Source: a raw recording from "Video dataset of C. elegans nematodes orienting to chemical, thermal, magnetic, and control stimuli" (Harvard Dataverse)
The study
The authors filmed groups of wild-type worms in chemical, thermal, magnetic and control conditions to compare their migration strategies; animal centroids were tracked from the films.

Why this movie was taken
It is one of several repeat thermal assays, not chosen for what it shows. Nominally 20-30 day-1 adult N2 C. elegans, raised at 25 C, were placed at the centre of a 10 cm agar square at about 23 C, in a 0.5 C/cm gradient (20 to 25 C edge to edge) present throughout. Its direction in the image is unknown. Worms arrive in a droplet and can crawl away only once it is absorbed, at an unrecorded time. Single greyscale view, no fluorescent marker: worms are small bright curves that merge when clumped and may leave or re-enter. Only the central ~36 mm is seen, about 56 µm/pixel (inferred). 360 frames, 5 s apart, about 30 min (inferred; no clock). Undulations are not resolved. Blurred-copy subtraction and background dimming leave dark halos around clumps and dim worms that hardly move.

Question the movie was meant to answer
How do the worms move and distribute from the centre over time in a thermal gradient, and is any image direction favoured?

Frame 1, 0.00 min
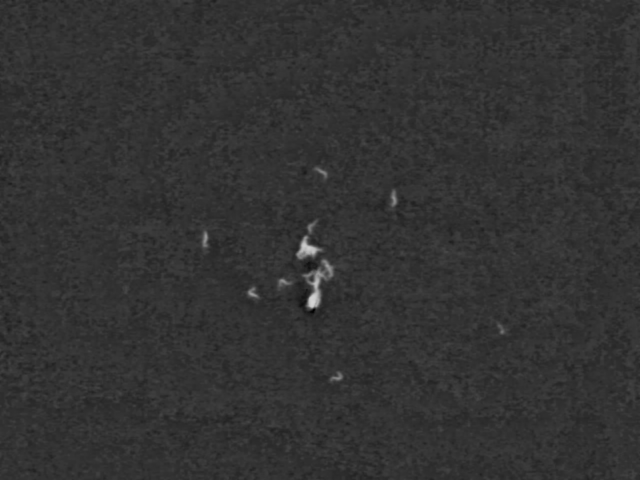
The system is a group of young adult C. elegans deciding where to crawl on agar with a shallow temperature slope. Each worm is about 1 mm long and moves by passing dorsoventral bends along its body-wall muscle, interrupting forward runs with reversals and turns. From other work, the paired AFD neurons in the head sense warming and cooling with great sensitivity through receptor guanylyl cyclases and cGMP-gated channels, and keep a memory of cultivation temperature. AIY and other interneurons use this signal to adjust turning and steering. These worms were raised at 25 C but start near 23 C, so memory could favour warmth, although attraction up a gradient from below the remembered temperature is often weak. The experiment asks whether the group drifts one way or simply spreads.

Dispersal has already begun: about eight worms lie separately, the farthest roughly 10 mm from the release area, so at least these have escaped the droplet. Most of the others probably remain in two central clumps, where overlapping bodies prevent a count; residual liquid or contact between worms may be holding them. The separated worms lie on several sides, and a single frame gives neither headings nor evidence of a preferred direction.

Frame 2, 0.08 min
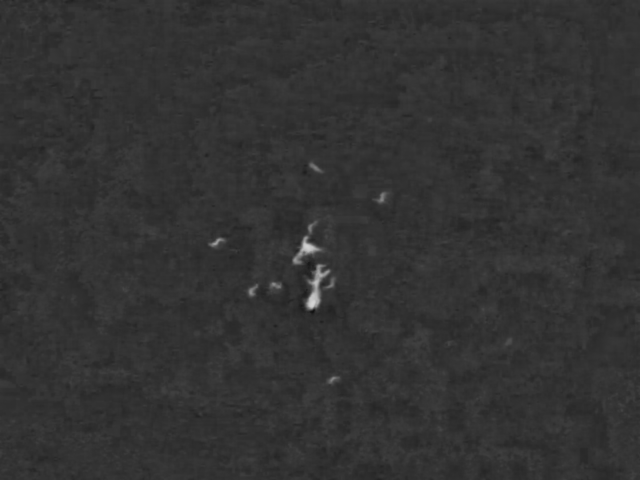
The free worms are actively crawling, but not along a shared heading. Over 5 s the two on opposite flanks each move about 0.6 mm inward, toward each other's side, while the farthest one shifts nearly 1 mm outward and one beside the lower clump moves about 0.5 mm away from it. These speeds, roughly 0.1-0.2 mm/s, fit ordinary crawling on agar, so these animals have traction. Others barely shift, perhaps pausing or turning; heads are not resolved, so runs and reversals cannot be told apart.

Even a worm travelling straight along the slope would feel only about 0.03-0.05 C of change in this time. From other work AFD can detect changes this small, but one step cannot show whether it is steering anyone.

In the lower clump, bodies rearrange within seconds: the side loop opens and one worm now lies apart beside it. The dense core stays put, consistent with worms still held by liquid or contact.

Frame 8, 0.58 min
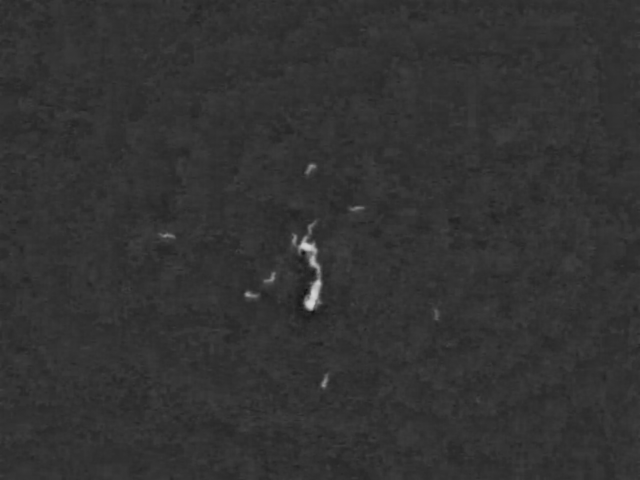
The free worms are breaking their paths into runs and sharp turns, so a heading lasts only seconds. The worm on the near flank crawls inward, bends into a hook, then runs about 3.5 mm back outward. The farthest worm also abandons its outward course and returns about 4.5 mm toward the group, at nearly 0.2 mm/s. Along the slope, runs this long would change temperature by about 0.2 C, well within AFD's known range, but spontaneous reorientation explains them equally well. These two worms and another outlying worm now travel toward the same side, too few and too briefly to show a preference.

The neighbouring pair beside the clumps barely travels; both worms become compact, then extend again, possibly through deep turns or coiling.

Lower-clump bodies rejoin and stretch into a bridge to the upper clump. The worm seen apart there earlier merged back, so that was not an escape. Capillary films or body contact probably hold the chain, while one worm is now peeling away beside the upper clump.

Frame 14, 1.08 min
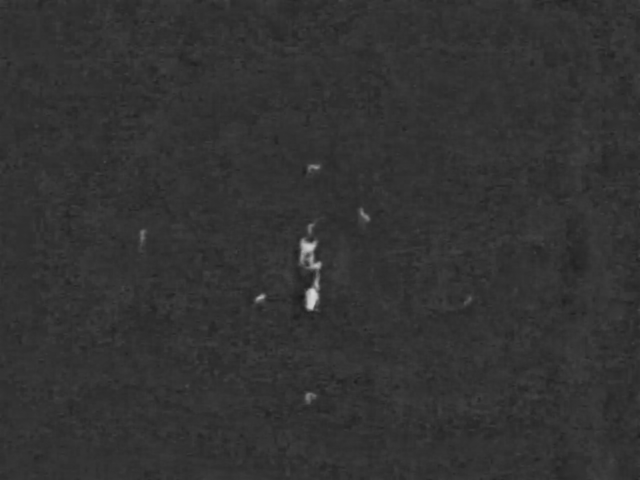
The group briefly becomes less dispersed, because free worms are being recaptured by the central chain. One of the neighbouring pair beside the clumps crawls inward at about 0.13 mm/s, touches the chain and merges. The worm I described as peeling away beside the upper clump also folds back into it, so that was not an escape. N2 is known as a solitary strain, its high-activity NPR-1 receptor suppressing aggregation, so chance contact and adhesion by residual liquid are likelier than social attraction. Inside the chain, bodies keep shifting: a loop opens below the upper clump and the link to the compact lower core thins.

The free worms do not share a course. The near-flank worm runs about 1.3 mm outward, changes posture, then stalls for roughly 20 s. The farthest worm lingers, then heads outward again, abandoning its return. The worm beyond the lower clump creeps outward. This looks more like individual run, pause and turn decisions than a common thermal drift.

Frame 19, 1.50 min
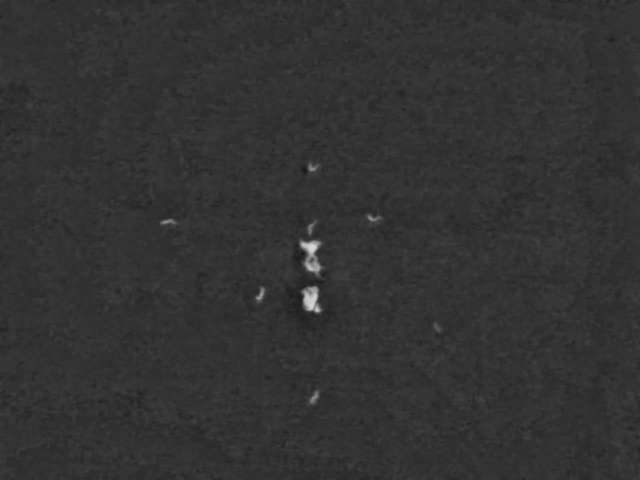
The clump chain splits in two without freeing a worm. The thin bridge, probably one or two stretched bodies held by a liquid film, is intact at 1.25 min and gone 5 s later. No new worm appears in the gap, so the bridging animals were probably drawn back into the clumps. Worms still writhe inside both: the upper group tightens into a ring with a body end trailing, and another body juts from the lower group's edge.

The stalled near-flank worm reorients after about 1.25 min and runs inward, accelerating to nearly 0.2 mm/s. The farthest worm, briefly too faint to follow, probably reappears about 2 mm inward and to one side, so its outward run did not last. The worm beyond the lower clump moves under 1 mm, then retraces its path, probably by reversing. The worm beside that clump compacts and extends without travelling. With both flank worms converging from opposite sides, the slope still imposes no visible common heading.

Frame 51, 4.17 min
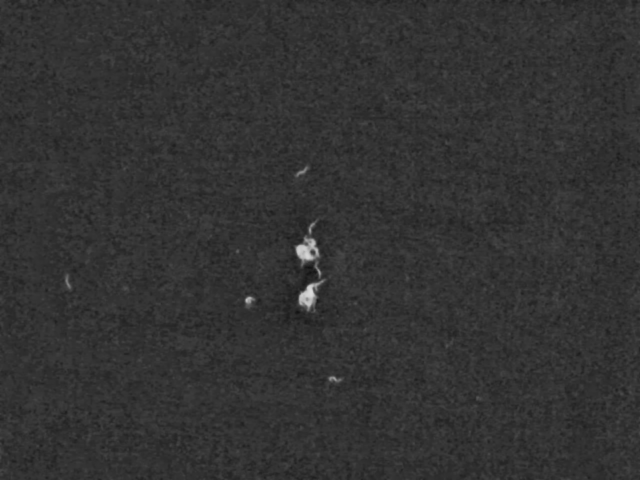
The small pool of free worms is exchanging members with the clumps and with the agar out of view. The worm facing the near-flank worm from the opposite side keeps crawling inward, reaches the upper clump by about 2.4 min and is gone from its flank by 2.8 min, so it was probably recaptured. The near-flank worm abandons the convergence seen earlier and ends over 6 mm farther out. The farthest worm runs outward at about 0.2 mm/s to the field edge, then disappears, probably having left. Long runs toward opposite sides argue against a strong shared thermal bias, though two worms cannot exclude a weak one.

The other free worms explore locally or merely change posture, the one beside the lower clump ending tightly curled. One just above the upper clump keeps its place and shape throughout, so it may be stuck, quiescent or injured.

The clumps loosen: worms in the gap separate and reattach, holes open in the upper mass, and bodies stretch between the two. Drying liquid probably gives them more traction, but no clear escape follows yet.

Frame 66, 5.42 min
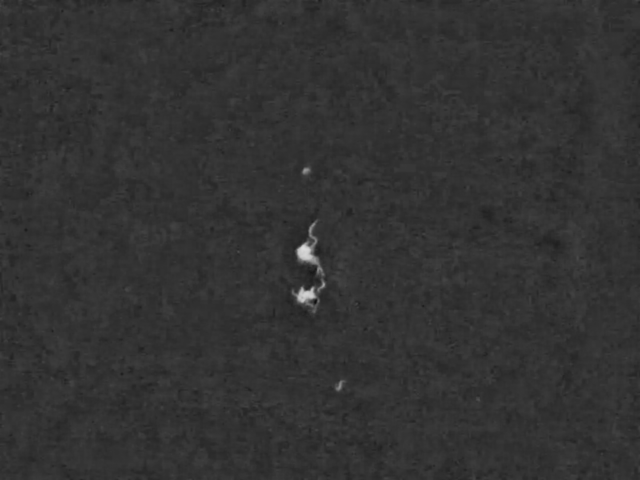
The free population shrinks through both routes seen before, one worm leaving and one recaptured. The near-flank worm runs outward, veers sideways, then resumes outward at 0.1-0.2 mm/s, covering about 6 mm before disappearing at the field edge after 5.17 min. Since the farthest worm probably left on the opposite side, departures still show no common thermal heading.

The curled worm beside the lower clump was only pausing: it uncurls, crawls nearly 3 mm to the upper clump and merges by about 5 min, probably through chance contact.

The two remaining outlying worms stay within about 1 mm. One passes through deep bends and reorientation into a compact coil, so it is active without making a run.

The lower clump loosens. One worm comes clear of its flank for about 10 s from 4.75 min but is drawn back by 5.0 min, and by 5.42 min one or more bodies form a curved bridge to the upper clump. They gain reach but not freedom. The still worm above the upper clump keeps its outer end fixed; a second body, probably another worm, curls against its inner end from 4.58 min, and that end then joins the mass.

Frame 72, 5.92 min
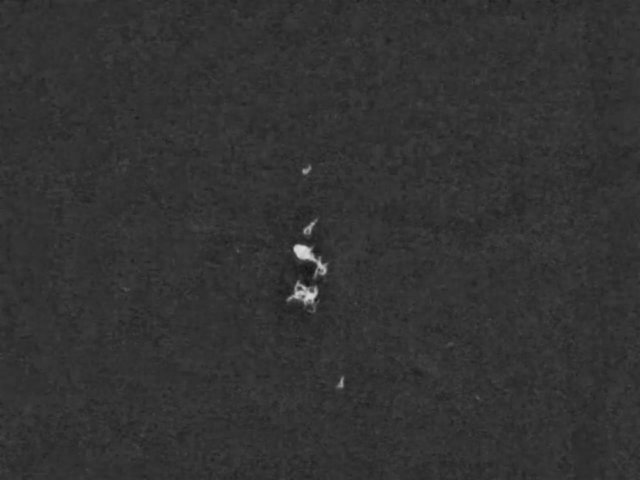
The aggregate is breaking into smaller groups, probably because its worms are gaining traction as the liquid holding them thins. Around 5.58 min the bodies joining the still worm to the upper clump pull free, and a forked outline shows that a second worm has probably come away with it. This supports the earlier guess of contact by another worm. The pair stays together, one body curling into a loop beside the fixed outer end, so the second worm has left the clump without dispersing.

By 5.67 min the bridge parts from the lower clump, and its worms stay attached to the upper one as a writhing tangle. The lower clump opens into separate loops and projecting bodies, whereas the upper core stays compact, perhaps still wetter or more tightly entangled.

Both outlying worms bend repeatedly with almost no net travel. With no worm making a run, this interval says nothing about thermal preference; release from the clumps still limits dispersal.

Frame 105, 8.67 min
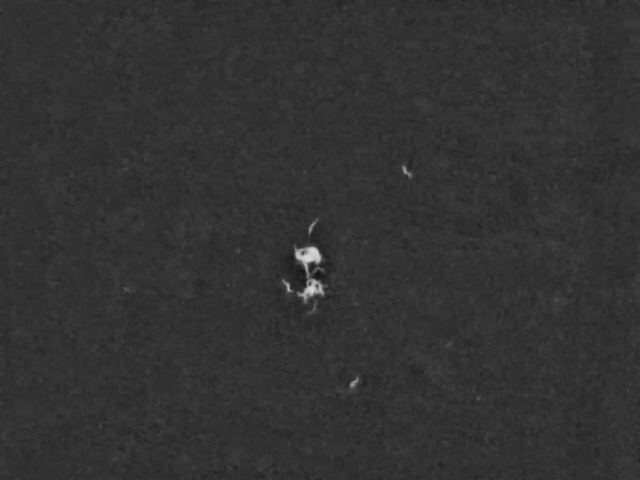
An outlying worm switches from prolonged local turning to a run, while the aggregate re-forms links instead of steadily breaking apart. Beyond the upper clump, the worm stays compact until about 7.33 min, then runs sideways about 3 mm in 25 s, near 0.12 mm/s. It then slows and bends its path, ending nearly 6 mm from its start. In other work, worms removed from food turn often before making longer runs, so this may be an ordinary change of search state. Its opposite counterpart keeps flexing within about 1 mm, so there is still no shared thermal heading.

By 6.83 min the looped partner of the still worm is gone, probably reabsorbed by the upper clump. The lower clump tightens by 7.33 min, then reopens, and bodies bridge the gap again from 8.17 min. This weakens my earlier reading of progressive break-up: contact or residual liquid still recaptures worms. By 8.67 min one extended worm lies just clear of the lower clump's flank, a candidate escape.

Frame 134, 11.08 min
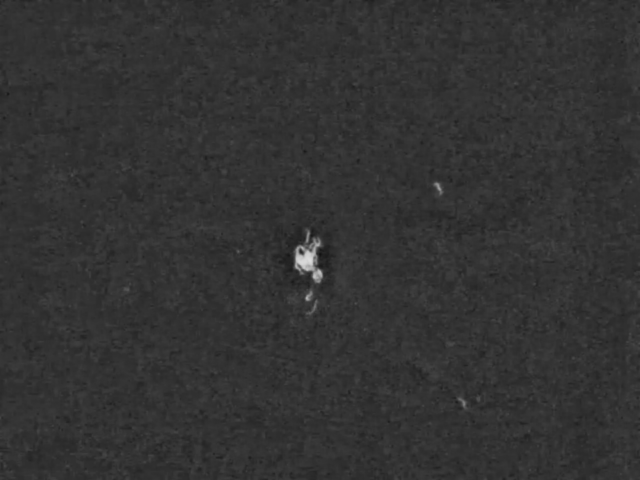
The two clumps are condensing into one, and it still holds its worms. The lower clump narrows into loops that join the upper clump by 10.25 min, then shrinks to a knot on its edge as bodies probably crawl or are pulled across. One curled worm is left behind, next to a faint, curved worm that has not moved. The candidate escape fails: it crawls up the flank, touches the upper clump by 9.83 min and merges. Contact and residual liquid still seem to beat traction here.

The still worm above now shifts inward by roughly 0.5-0.8 mm as clump bodies reach it, so it is not fixed to the agar; the movement may be passive.

The worm that had only been flexing now runs sideways about 5 mm at 0.1 mm/s, loiters from 9.5 min, then runs again after 10.67 min on a sharply turned course. The other outlying worm creeps about 2 mm. Both end farther out on the same flank, but two worms, one having changed course, cannot establish a thermal preference.

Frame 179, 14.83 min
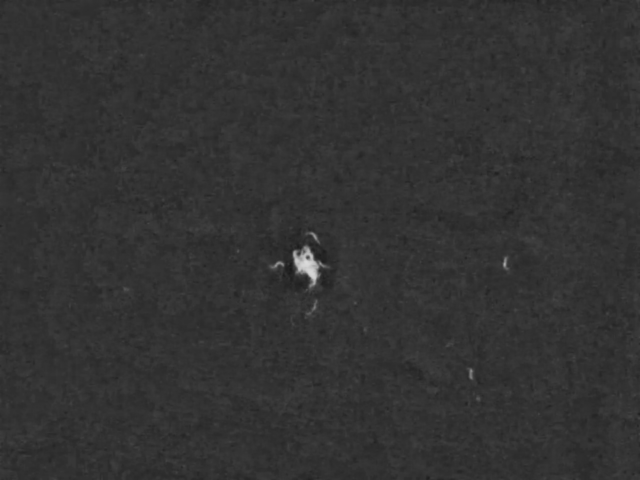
The aggregate first condenses further, then starts to let worms go, briefly. By 11.67 min the curled worm left behind is gone from its place, probably drawn in. Two bodies projecting near the still worm fold back by 12.33 min, and the mass then stays compact until at least 13.58 min. By 14.08 min holes have opened and one worm has come clear of one flank while another extends beside it. The free one runs about 2 mm outward by 14.33 min, then backs or turns and returns at about 0.25 mm/s, touching the projecting body by 14.50 min, so an animal with ample traction still came back. By 14.75 min one of these two lies just clear of the clump, and another body reaches out on the opposite side. Crawling force may now be overcoming liquid and contact, but recapture remains easy.

The still worm above is bent into a hook by about 11.6 min, while bodies lie against it, and holds that shape, consistent with a passive bend and with quiescence or injury.

The outlying worm nearer the upper side drifts outward, turns after about 13.6 min, then runs sideways at about 0.09 mm/s. The other holds nearly still from 12.33 to 13.58 min before moving again. Their courses differ, and the releases occur on opposite flanks, so no thermal bias is evident.

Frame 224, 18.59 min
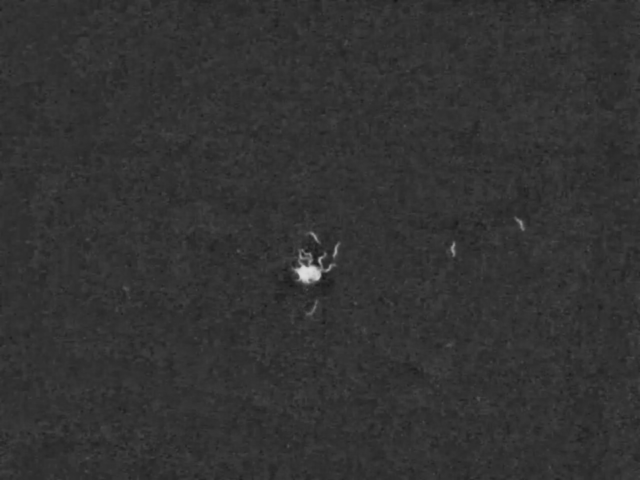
The two outlying worms meet, then separate, showing that contact alone does not hold these animals together. Both run inward 2-3 mm by 15.50 min, then turn back outward by 16.09 min. After 16.67 min the lower one probably runs about 5.5 mm toward the other, near 0.14 mm/s, and their bodies touch or nearly touch at 17.34 min. By 18.00 min they are apart, one coiled into a ring, probably an omega turn perhaps prompted by touch. They then leave in opposite directions, so again no shared thermal heading appears. Their parting supports residual liquid and entanglement, rather than social attraction, as what holds the central clump.

There, the worm just clear at 14.83 min is gone by 15.50 min, and another that reaches the faint worm below at 16.09 min disappears too, both probably recaptured. Later the clump frays: by 18.59 min several bodies extend from a compact core and one worm lies clear. More animals seem to be gaining traction, but escape is unproven.

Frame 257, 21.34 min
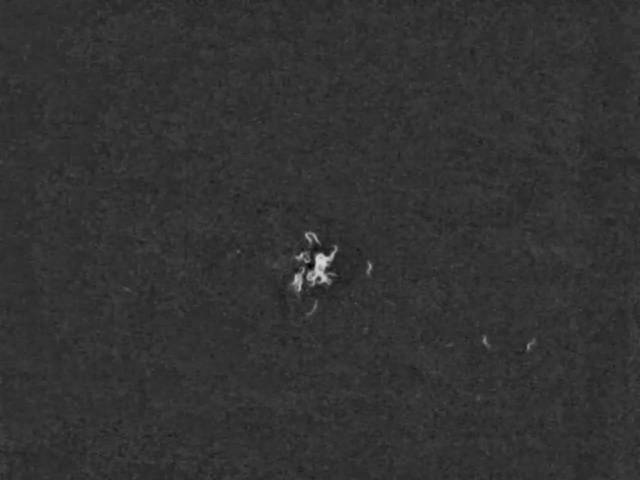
The central aggregate is loosening, although release is still partly reversible. Its compact core opens into a lacework of projecting bodies by 20.42-20.84 min, then separates into a main tangle and at least two smaller groups by 21.34 min. More worms probably have room and traction to push against the agar as liquid bridges weaken. The worm lying clear at 18.59 min gets over 4 mm from the clump's centre, a second follows by 19.75 min, and a third clears the same flank by 20.17 min. The first two touch or nearly touch end to end and part, so contact alone does not hold them. Both then crawl back, one to the still worm and the other to a body stretched from the core, and both have probably rejoined by about 20.7 min. The third stays free about 3 mm away.

After 19.50 min the two outlying worms, having parted, both run about 6 mm toward the lower side. They pass within about 1 mm of each other near 20.84 min, then separate. This is their clearest shared course so far and could reflect AFD-guided thermotaxis, but two worms on one sideways leg could match by chance, and the gradient's direction is unknown.

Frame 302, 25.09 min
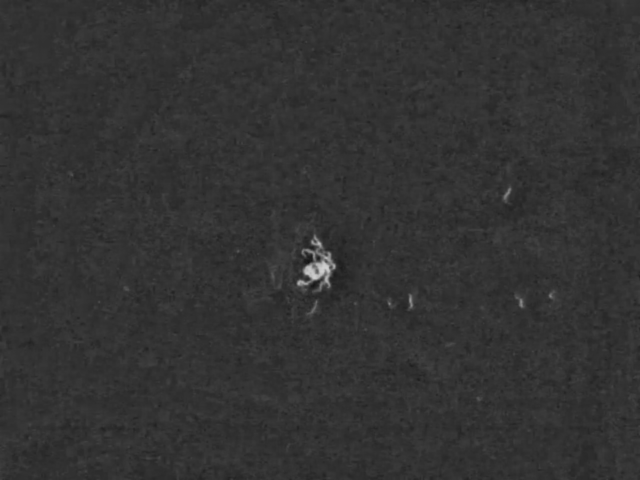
The clump gains escapees that stay free, yet its core still holds most of the group. Two new animals clear the flank nearest the outlying pair by 22.00 min, joining the worm already free there. Two of the three touch near 22.34 min and part; the third vanishes by 22.59 min, probably recaptured, as do the side groups and a worm that came off the opposite flank. Faint streaks remain on the agar there, probably crawling tracks.

One of the two still free runs about 6.5 mm between 23.17 and 23.84 min, near 0.16 mm/s, reaching 13 mm from the clump's centre before turning back toward the lower side. The other loiters and curls 4-5 mm away, then stays almost in place from 23.9 to 24.6 min. When it moves on, a small bright spot remains where one end rested. Laid eggs would fit, since in other work VC motor neurons slow locomotion during egg release (PMC5142809), but a scrape in the agar would fit too.

Bodies spread again from a compact core only after 23.84 min, so traction and adhesion remain closely balanced.

The outlying pair's shared course breaks down; they diverge, and both later return upward. The clearly free worms now occupy one side, perhaps a weak thermal bias, but their headings differ and release itself may be one-sided.

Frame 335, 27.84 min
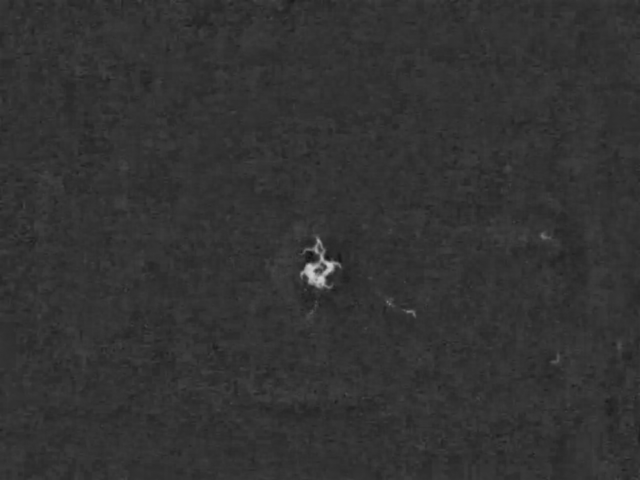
Free worms keep patrolling one flank, while the clump releases no clear new escapee. The nearest free worm crawls inward about 1.5 mm by 26.00 min, back to the bright spot it left earlier, and lies with one end at or beside it until about 27.3 min, nearly 4 mm from the clump's centre. It then moves outward about 2 mm and the spot stays behind. A second long pause at the same place fits renewed egg laying or a local snag in the agar, though neither is resolved. The worm never touches the mass, so its staying free does not test whether adhesion has weakened.

The three outlying worms all shift toward the lower side until about 26.00 min, then diverge. After 26.50 min one runs upward at roughly 0.12-0.15 mm/s, then turns back inward; another moves slowly, and a third shuttles near the field edge. Their crossing courses make identities uncertain. Staying on one flank could reflect a weak thermal bias, but the repeated turns also fit local search after one-sided release.

The clump's bodies still writhe: a branching chain stretches from its top, and by 27.84 min the core opens into a ring. Entanglement and residual liquid probably still outweigh crawling force.

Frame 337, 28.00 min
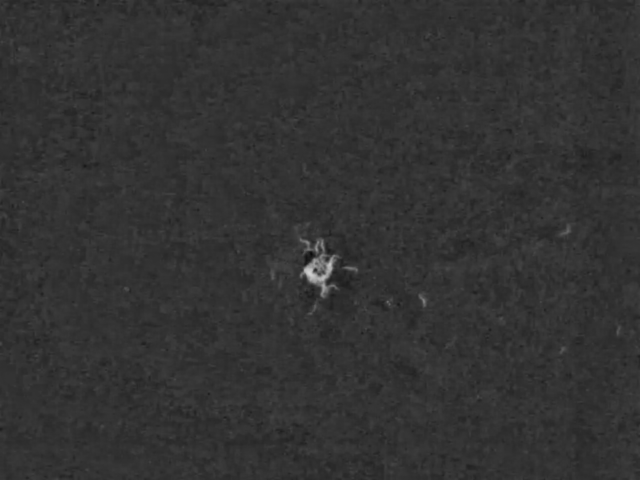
The clump's worms push outward together, and one comes free within 10 s. The worm projecting from the flank facing the free animals is still close to the mass at 27.92 min. By 28.00 min it lies straight, with bare agar behind it, so its crawling force has probably overcome adhesion. Earlier releases often ended in recapture, so this is a candidate escape. The chain on top breaks into separate projecting bodies, others reach out below, and the ring-like core opens further, consistent with weaker liquid bridges and less entanglement.

The nearest free worm goes outward, then bends upward, covering just over 1 mm. The upper outlying worm abandons its inward course and moves about 1 mm outward. The lower one and the edge worm shift upward by about 0.5 and 0.9 mm. All four thus share some upward movement, which would fit AFD-guided steering, but 10 s is too short to tell this from coincidental turns, and earlier shared courses dissolved.

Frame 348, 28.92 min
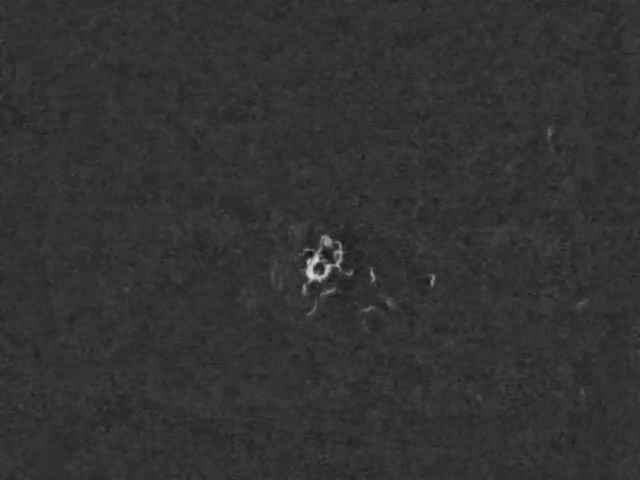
The clump is now letting worms go in quick succession. The candidate escape from 28.00 min curls close to the mass at 28.34 min, then crawls outward to about 3 mm from the clump's centre. A second worm breaks from the lower flank by 28.34 min and gets about as far, and by 28.92 min a third lies just clear below. Release is still reversible, because a worm freed on top by 28.17 min is rejoining by 28.50 min. The core opens into linked loops, consistent with weaker liquid bridges and less entanglement.

The shared upward movement breaks down. The nearest free worm runs up about 3 mm, coils into a ring at 28.50 min, probably an omega turn, then heads back down. The upper outlying worm keeps running upward for over 5 mm, near 0.1 mm/s, and the lower one follows later. The edge worm instead turns inward and down by over 4 mm. Individual turns still mask any thermal steering, and one-sided release could explain why free worms favour this flank.

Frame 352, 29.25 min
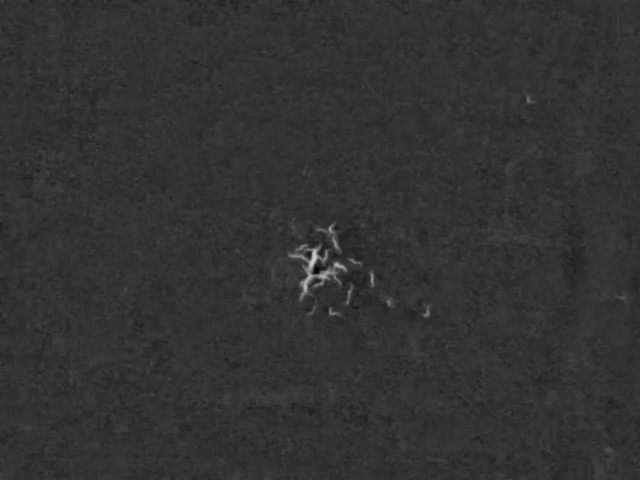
The clump's core is unravelling: by 29.25 min its ring and linked loops have opened into a sprawl of separate-looking bodies radiating on all sides. A touching pair now lies clear on top and another worm lies just off the outer flank. With less body overlap, each worm probably shares less liquid film with its neighbours, so release could become self-reinforcing, though recapture remains possible.

The worms freed earlier are staying free. Two below the clump cross in opposite directions, passing about 1 mm apart around 29.17 min without touching, so this does not test adhesion, while the flank escapee bends and reorients almost in place. Releases on top now weaken my idea that escape is one-sided.

Outlying worms still diverge. The upper one runs about 2 mm upward and inward, another goes about 2 mm outward, and a third runs over 3 mm down and outward at nearly 0.2 mm/s. The nearest free worm keeps heading down, so no common thermal course appears.

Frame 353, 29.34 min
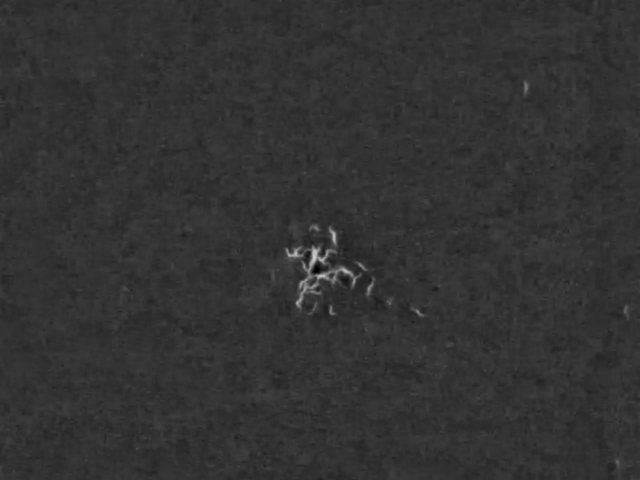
The sprawl keeps spreading, but it still catches worms. The touching pair on top separates within 5 s, leaving about 0.5 mm of bare agar between the two bodies, and the worm off the outer flank moves about 0.4 mm farther out. One of the two worms below the clump instead moves upward by roughly 0.8 mm just as a body from the flank reaches outward, and the two now touch or overlap. That qualifies my statement that the earlier escapees stay free: one may be recaptured, although worms have also met and parted, so contact alone does not settle it. Bodies also extend toward the faint worm below, probably because there is now room to push against the agar.

The outlying worms keep to individual courses. One continues upward and inward by about 0.7 mm, two move down and outward by nearly 1 mm, and the nearest free worm straightens from a hook and shifts inward. No shared thermal heading emerges.

